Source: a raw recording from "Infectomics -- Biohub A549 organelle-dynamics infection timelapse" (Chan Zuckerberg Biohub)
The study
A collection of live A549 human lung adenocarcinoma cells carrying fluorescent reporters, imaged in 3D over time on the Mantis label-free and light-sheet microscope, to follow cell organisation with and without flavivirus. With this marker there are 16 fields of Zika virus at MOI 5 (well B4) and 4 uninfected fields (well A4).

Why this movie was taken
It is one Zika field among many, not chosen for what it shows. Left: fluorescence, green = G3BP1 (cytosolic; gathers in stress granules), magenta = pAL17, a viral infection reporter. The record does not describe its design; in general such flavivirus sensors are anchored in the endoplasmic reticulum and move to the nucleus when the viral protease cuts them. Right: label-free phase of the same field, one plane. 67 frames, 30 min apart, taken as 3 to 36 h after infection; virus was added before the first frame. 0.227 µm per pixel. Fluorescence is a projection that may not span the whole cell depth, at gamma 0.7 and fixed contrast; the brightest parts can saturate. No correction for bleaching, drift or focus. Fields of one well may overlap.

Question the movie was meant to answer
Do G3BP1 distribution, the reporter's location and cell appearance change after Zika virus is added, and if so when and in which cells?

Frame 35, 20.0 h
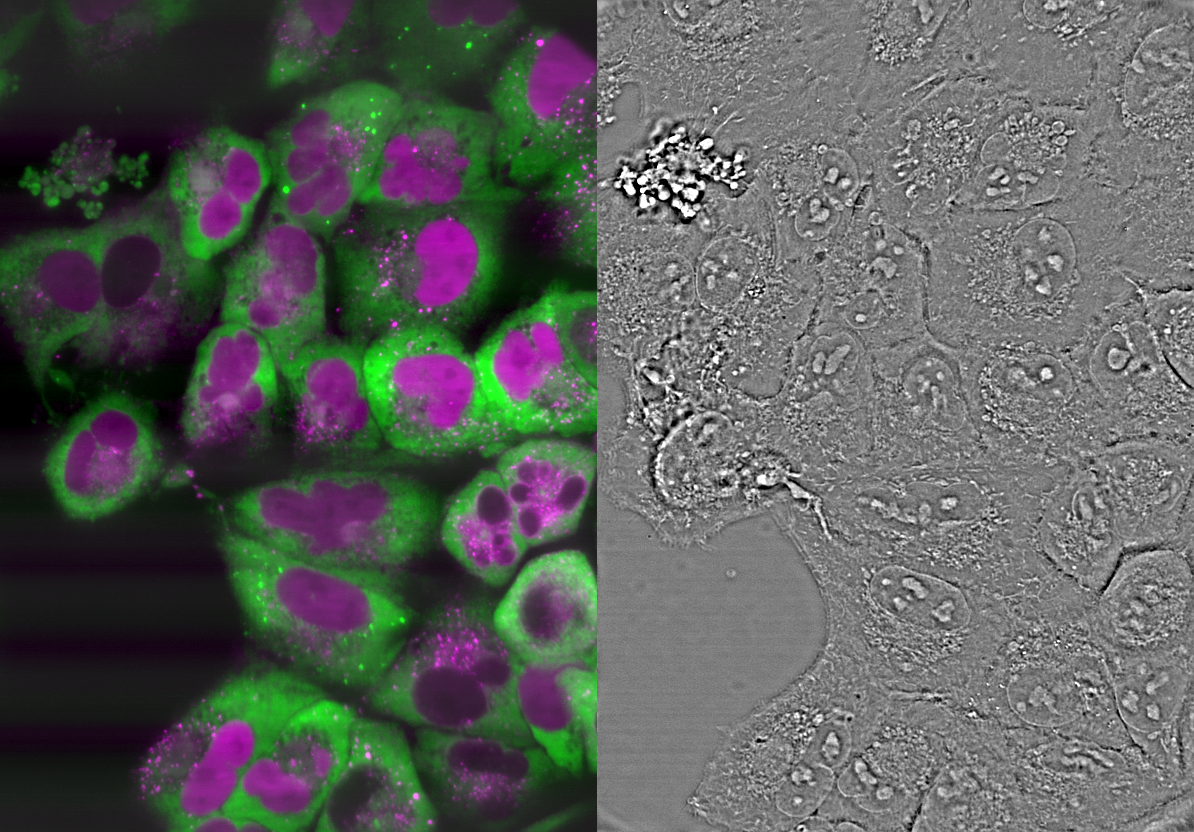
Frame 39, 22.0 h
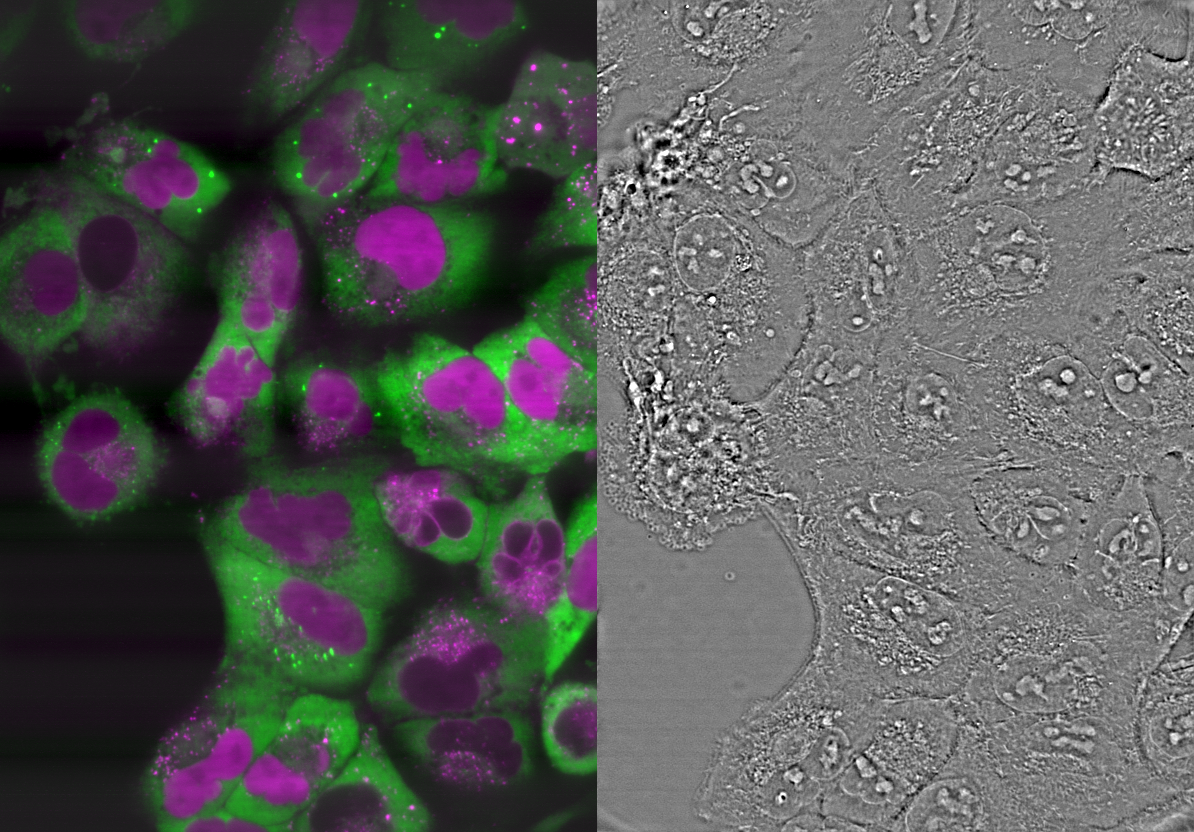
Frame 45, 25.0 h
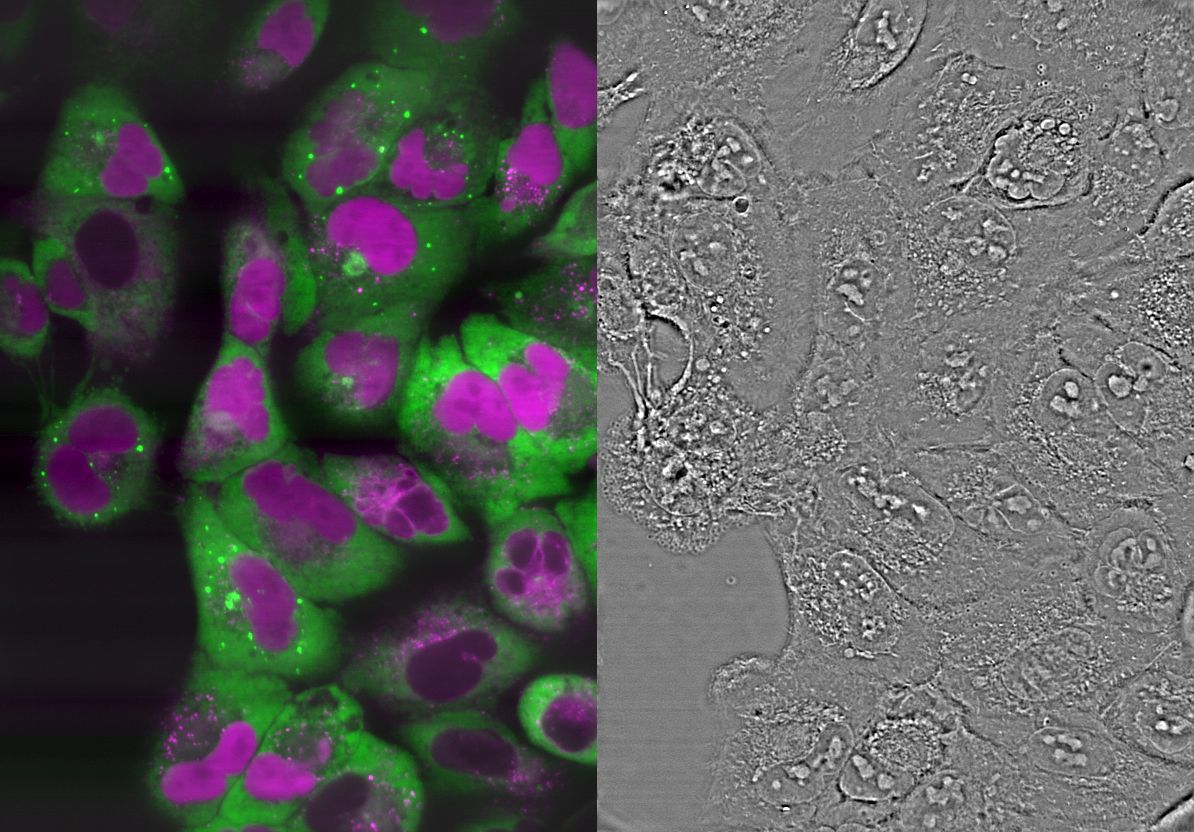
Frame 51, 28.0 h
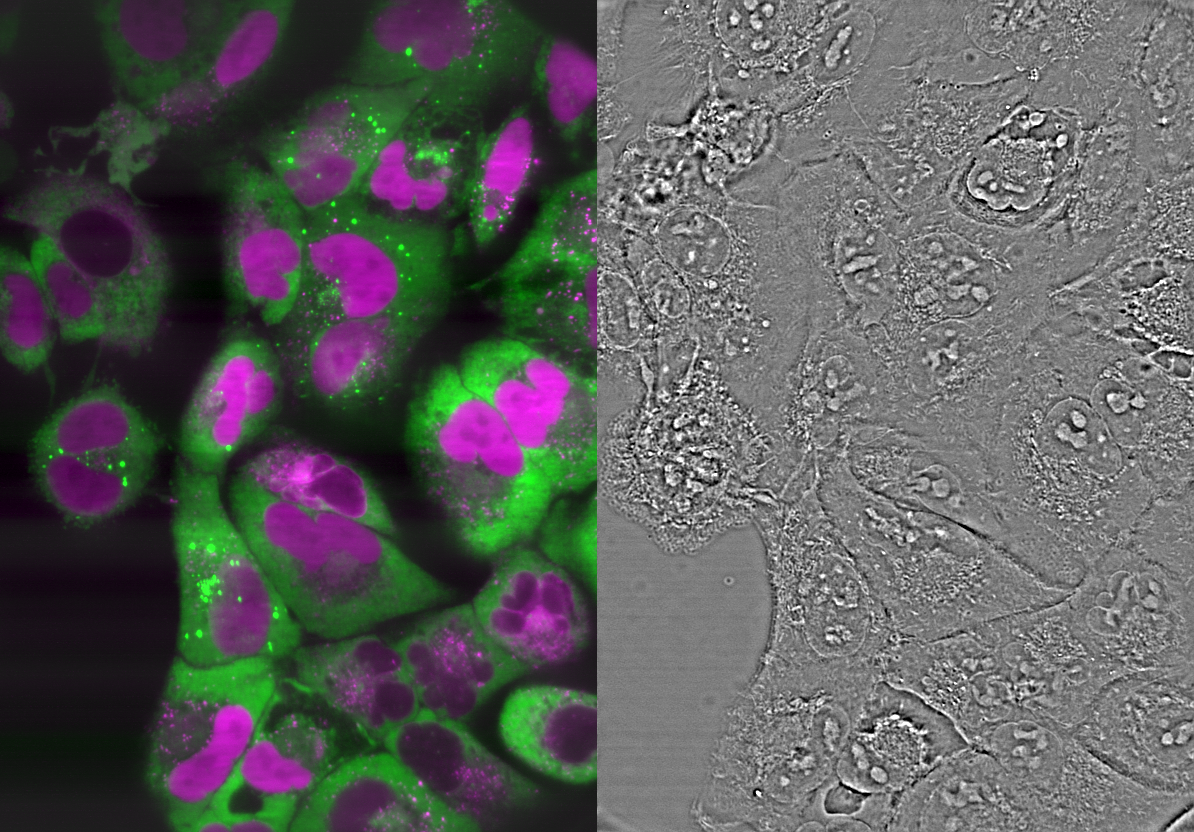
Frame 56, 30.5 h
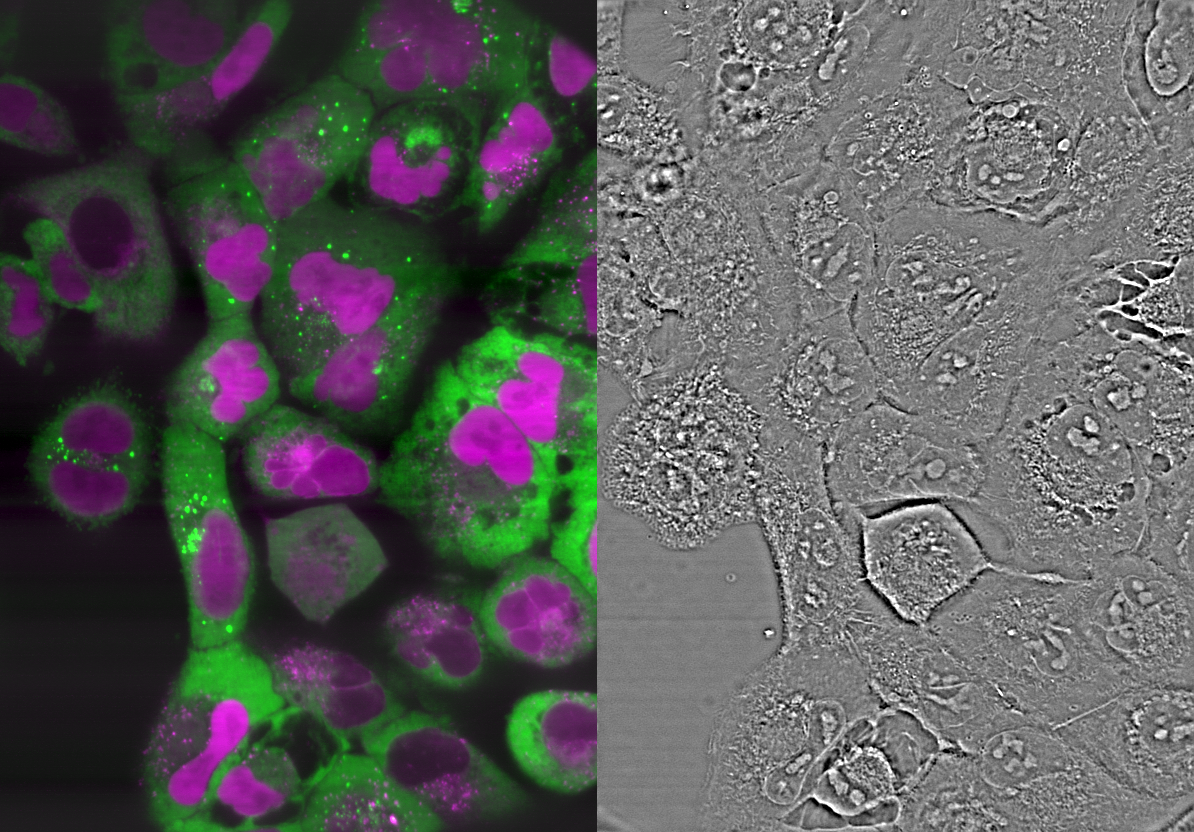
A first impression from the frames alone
G3BP1 enters the perinuclear zone in weak G3BP1 expressers but appears excluded in strong ones. Seen: in the upper vacuolated cell the zone beside the nucleus starts G3BP1-poor and fills at about 28 h. The lower daughter of the second division holds a hazy patch from about 18 h that becomes G3BP1-granular at about 28-30 h. The large-nucleus cell and the one below it gain perinuclear G3BP1 at about 23.5-25 h. The zones of the bright pair and the lower free-edge cell stay G3BP1-poor to the end. The recruiting cells are among the dimmer G3BP1 cells and the excluding ones among the brightest. Known: G3BP1 has been reported with double-stranded RNA at Zika replication sites in Huh7 cells (PMC6613768). Inference: the zone may mature from excluding to recruiting, or may hold a limited amount of G3BP1 that looks poor only against bright cytosol. These two readings predict different absolute intensities.

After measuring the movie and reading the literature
Stress protein enters Zika perinuclear zone in some cells
In some Zika-infected lung cells a zone beside the nucleus that was poor in the stress-granule protein G3BP1 later fills with it, in bright as well as dim cells, so a high level of the protein does not by itself keep it out.

Zika gathers endoplasmic reticulum beside the nucleus into a replication compartment (PMC10754076). Many infected cells here develop such a juxtanuclear zone, but no viral or ER marker is present, so its identity is inferred. The first reader saw it fill with G3BP1 in dim cells and stay poor in bright ones.

The events named in the main movie are largely real. Zone G3BP1 rises to 31-33 in the upper vacuolated cell near 27-28 h, to 37 in the large-nucleus cell near 24 h and to 37-40 in the lower daughter near 29 h. The bright pair, free-edge cell and neighbour never fill. Filled zones hold more G3BP1 in absolute terms (median 44 against 15), so the general effect is not contrast against dim cytosol.

As a rule, the dim/bright split fails. Among cells followed in time, 5 of 6 dim and 4 of 10 bright cells gained at least twofold and ended above cytosol. The four bright ones (A2, A4, B4, C13) began with zones at 0.2-0.7 of cytosol and ended at 1.3-2.9. These cells were selected, so the fractions are not rates, and a bias towards dim cells remains possible: the late ratio falls with late brightness (rho -0.58). Early brightness, free of depletion by recruitment, shows no significant difference (p 0.16 overall; p 1.0 in the other fields, only 11 against 6 cells). Measurement also went against my first reading: three bright neighbours that looked filled proved to be one with barely changed zone but lost cytosol, one unfilled, and one with a small gain.

Age alone does not explain the difference, since some of the earliest reporter-filled nuclei belong to lasting excluders. Nearby puncta track recruitment in cells of matched cytosol (rho 0.72), but weakly overall (rho 0.34), and counts of at least four puncta do not differ (7/22 against 4/20, p 0.49). I infer a late cell-state change, perhaps granule assembly, that brings G3BP1 into or onto the zone. Granules beside or above it are nearly as likely. The projection could lay them over the zone, and rounding or vacuolation could raise ratios, though flat cells recruit too. Unprojected stacks were not available.

Two uninfected fields show no such filled zone by eye. The infected fields share one well and may overlap. Both end states are in print: not enriched in A549 (PMC10830107) and overlapping dsRNA in Huh7 (PMC6613768). What may be new is the passage from one to the other in 5 living cells.

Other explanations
1. Stress granules or RNase L bodies gathering at the centrosome, beside or over the zone: about 35%, overlapping with the main reading. For: compact grainy clusters in M2, M10, B4, C13. Against: broad filling in B1, A1, M1.
2. Expression sets the outcome. As a strict rule about 3%: 4 of 10 bright cells recruit. As a bias about 25%: for, 5/6 dim against 4/10 bright, main-movie split, late rho -0.58; against, no early difference in the other fields, small and selected samples.
3. Fixed limited amount, seen only against dim cytosol: not general, since 9 of 16 gain at least 2-fold and zone medians are 44 against 15. It does fit A5, whose ratio rose because cytosol fell.
4. Age alone: about 10%. Pair nuclei reach reporter about 50 by frame 26 and the free-edge nucleus 42 by frame 29, with no recruitment later; M1 and M4 pass 40 at about 23-24 h and fill at about 27-28 h; M10 clusters below 40. Reporter is an imperfect clock.
5. Rounding, vacuolation or projection depth: about 10-15%. For: M1 and A3 vacuolate. Against: flat A1, A4, C13 and M2 recruit; vacuolated M7 does not.
6. Tag aggregation: not separable here.

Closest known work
PMC10830107 (opened), nearest: A549 RNase L-knockout cells, Zika, fixed at 24 h. G3BP1 does not enrich in replication organelles; about 10% of cells have stress granules; eIF4A inhibition makes viral RNA (shown for West Nile virus) condense with G3BP1. Same: virus, parent cell, time. Differs: fixed, no following of single cells, no sorting by expression.
PMC6613768 (opened): Huh7, Zika MOI 5, one day; strong G3BP1 overlap with dsRNA. Same: recruitment. Differs: fixed, other cell type, no earlier excluding phase.
PMC10754076 (opened): live Zika in HeLa; ER clusters converge into perinuclear compartments with dsRNA and NS proteins. Supports zone identity; no G3BP1 in the passages returned.
PMC12282152 and PMC13387004 (abstracts only): arterivirus recruits G3BP1 to replication sites; in hepatitis C, G3BP1 reaches lipid droplets hours after Core.
Left as new: the change from G3BP1-poor to G3BP1-rich within single living cells, seen in 5 cells.

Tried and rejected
Late ratio against late cytosol as the expression test: partly circular; early cytosol used as well. Eleven early tracks dropped after viewing the montage, by eye. Automatic track of the lower pair zone drifted; replaced by hand discs, of which the frame 39 disc also missed. Many M4 cytosol discs and several other discs in a check fell off the cell, so M4 is judged on absolute zone gain only. My own earlier claim that three bright other2 cells all fill failed when measured. B1 was called moderately bright; its early cytosol is 16-26 and it shows no earlier exclusion. Whole-field puncta counts: other2 starts at 130 with no clean rise, so the detector is weak. Nuclear reporter does not separate recruiters from excluders (p 0.22).

